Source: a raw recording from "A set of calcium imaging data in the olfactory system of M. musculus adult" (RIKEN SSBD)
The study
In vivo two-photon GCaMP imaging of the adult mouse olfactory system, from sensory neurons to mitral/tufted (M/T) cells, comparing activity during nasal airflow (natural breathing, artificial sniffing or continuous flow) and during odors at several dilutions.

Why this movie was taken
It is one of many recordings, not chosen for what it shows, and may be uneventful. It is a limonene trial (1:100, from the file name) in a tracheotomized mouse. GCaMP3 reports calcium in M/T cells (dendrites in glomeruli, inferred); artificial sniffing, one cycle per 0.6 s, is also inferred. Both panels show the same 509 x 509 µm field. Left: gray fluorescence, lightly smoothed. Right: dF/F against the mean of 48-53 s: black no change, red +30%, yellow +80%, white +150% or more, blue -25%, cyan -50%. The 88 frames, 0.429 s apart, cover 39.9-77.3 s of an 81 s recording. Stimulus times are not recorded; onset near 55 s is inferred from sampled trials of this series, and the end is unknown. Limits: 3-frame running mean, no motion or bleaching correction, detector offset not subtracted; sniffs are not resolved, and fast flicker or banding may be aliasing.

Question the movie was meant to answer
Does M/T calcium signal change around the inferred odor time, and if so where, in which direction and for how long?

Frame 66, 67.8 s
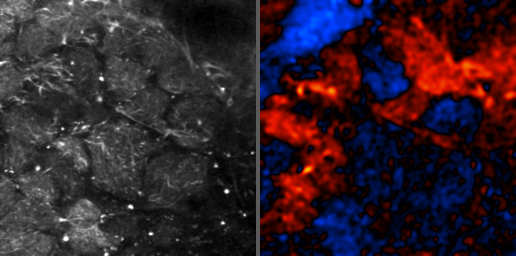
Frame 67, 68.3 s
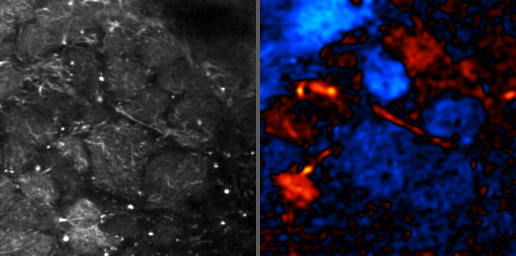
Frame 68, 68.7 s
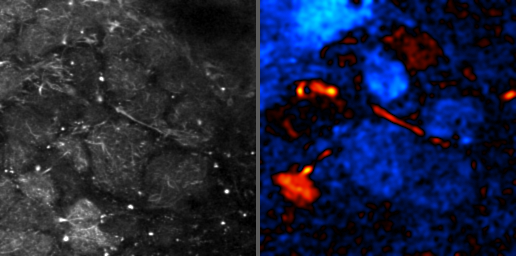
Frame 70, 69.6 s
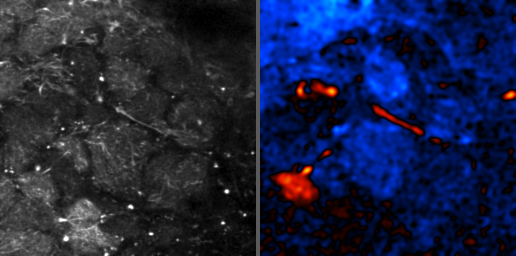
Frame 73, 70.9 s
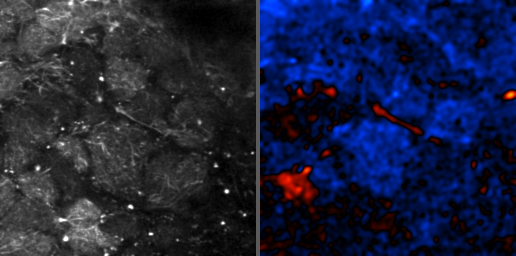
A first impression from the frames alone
A single interglomerular process responds mainly at odor offset. Seen: this neurite does not stand out during the 12 s of strong excitation. It appears at 67.8 s, brightens along its length by 68.7-69.6 s while tissue on both sides falls below reference, then fades by about 73.4 s. Unlike the lowest flanking glomerulus and the bundles, it shows no obvious odor-period gain, so rebound of a previously excited dendrite does not fit well. It runs along a glomerular border rather than filling a tuft, and it fades later than the bundle segments. Inference: one M/T dendrite or axon driven by falling odor, or a cell released from odor-time inhibition. M/T cells responding to falling concentration are known from other work [PMC6397952]. The identity of this process is not known.

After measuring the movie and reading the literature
One nerve fiber lights up when odor ends
In a mouse's smell center, one thin nerve fiber running between glomeruli shows no measurable response of its own during about 12 seconds of limonene, then brightens as the odor response of its neighbors collapses, in both of the two trials examined.

What cannot be tested comes first: there is no blank trial, no change of odor duration and no z-stack. Cause, cell type and connection of this process are therefore inferred.

What is seen is one process in one field, in 2 of 2 limonene trials. A thin straight line of about 100 µm lies on the seam between the largest tuft and the glomeruli above. It is faintly visible at rest and stands out once the odor response ends. Its fitted amplitude goes from 18.0 to 43.8 in the first trial and from 18.5 to 56.1 in the second. The rise covers 58 and 60 of 60 positions along it. Half-rise is at 68.05 and 68.26 s, just after five odor-excited regions lose half their signal at 67.68-67.97 s, a lag near one frame. None of 3,456 random lines reached half this effect, and drift in the main movie was at most 0.3 px.

The key test was whether the line also responds during odor. Raw intensity rises about 20%. But the gain declines smoothly across the seam with no bump on the line, and flanking tissue in one trial predicts the line's odor course in the other within about one unit, against 20-33 units at offset. A small gain proportional to the neighbors remains possible.

Several results go against the first reading or mine. Inhibition during odor is not shown: two contrast measures fall, but spill from a bright neighbor explains that. The line does not consistently fade later than the other segments. It is one of 6 components with an offset gain; the other five also have odor gain. Puncta with stable odor amplitude dim by about 10% at offset, so focus is not proven perfectly constant, though that would not brighten one line transiently. No soma or home tuft was found, so 'interglomerular' is position only.

The running mean limits timing but could not create the rise, and the gray panel avoids the dF/F reference. 

Release from odor-evoked inhibition is the most likely cause (about 0.55); active OFF drive or an airflow step remain open. Nearest in print, mouse M/T dendrites have separate, anticorrelated ON and OFF ensembles, and 3% of responding juxtaglomerular cells are OFF cells. The concentration-step paper gives weak support. What is left as new is a traced single-neurite segment with this behavior, a modest addition; the source paper was not available.

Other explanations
1. Active OFF drive (falling-concentration input, feedback): about 0.20; same timing, not separable here.
2. Airflow or mechanical step at valve closure: about 0.13. Needs a blank trial, which is unavailable. The collapse of the odor map fits odor removal but a flow step could coincide.
3. Odor-excited process masked by neighbors, plus an OFF burst: about 0.07. The gain profile has no bump on the line and the regression residual is about 0-1 units. The regression cannot exclude a small gain proportional to the neighbors. Five of the 6 offset-gain components in the field do have odor gain plus an offset rise.
4. Focus or sideways shift, or unmasking alone: <0.05. Drift is sub-pixel, raw intensity itself rises, and the signal decays back. Against my reading: puncta with stable odor-period amplitude (61 and 47) have median OFF ratios of 0.89 and 0.90, not 1.0; many lie in tissue that itself falls, and a loss of focus would dim, not brighten, an isolated line.

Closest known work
Nearest: PMC13066794 (passages read): two-photon GCaMP6f in mouse M/T glomerular dendrites; distinct, anticorrelated ON and OFF ensembles; release of inhibition proposed. Same: offset activity in M/T dendrites. Differs: pooled glomeruli, awake, 5 s odors. Left as new: one traced segment of a neurite on a glomerular border with an offset rise and no local odor gain.
PMC3578271 (passages read): juxtaglomerular OFF cells, checked with three durations; 3% of responding cells, 2% of responding glomerular regions. Differs: cell bodies and regions, synthetic dye.
PMC6397952 (passages read): M/T cells selective for concentration steps; 46 of 49 fire more for increases and less for decreases, so weak support for excitation by falling odor.
PMC4219419, PMC8059884 (passages read): no matching offset-only neurite in those passages.
PMC6620393 (abstract only): vasopressin tufted-like cells mainly inhibited by nerve input; a candidate type only.

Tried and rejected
Drift, saturation, repeated frames: rejected. Unmasking alone: rejected, raw intensity rises. Random lines: 0 of 3,456 in either movie reach half the effect. Odor-time inhibition: not shown; the contrast drop is accounted for by neighbor spill. Later fading than other segments: not supported. Sole offset signal in the field: rejected; 6 components in all, of which the line alone lacks clear odor gain. Conduction along the line: no ordered delay, not resolvable. Tracing: a short piece near (182,139) shares the course; no soma or tuft found.
Processing: the running mean blurs timing by about a frame but cannot create the rise. I used the gray panel, not dF/F, so reference choice and offset do not produce it; gray values were inverted from 8-bit gamma, so amplitudes are approximate. The excerpt stops at 77.3 s. A single plane cannot show where the process goes, and could make separate pieces look like one.

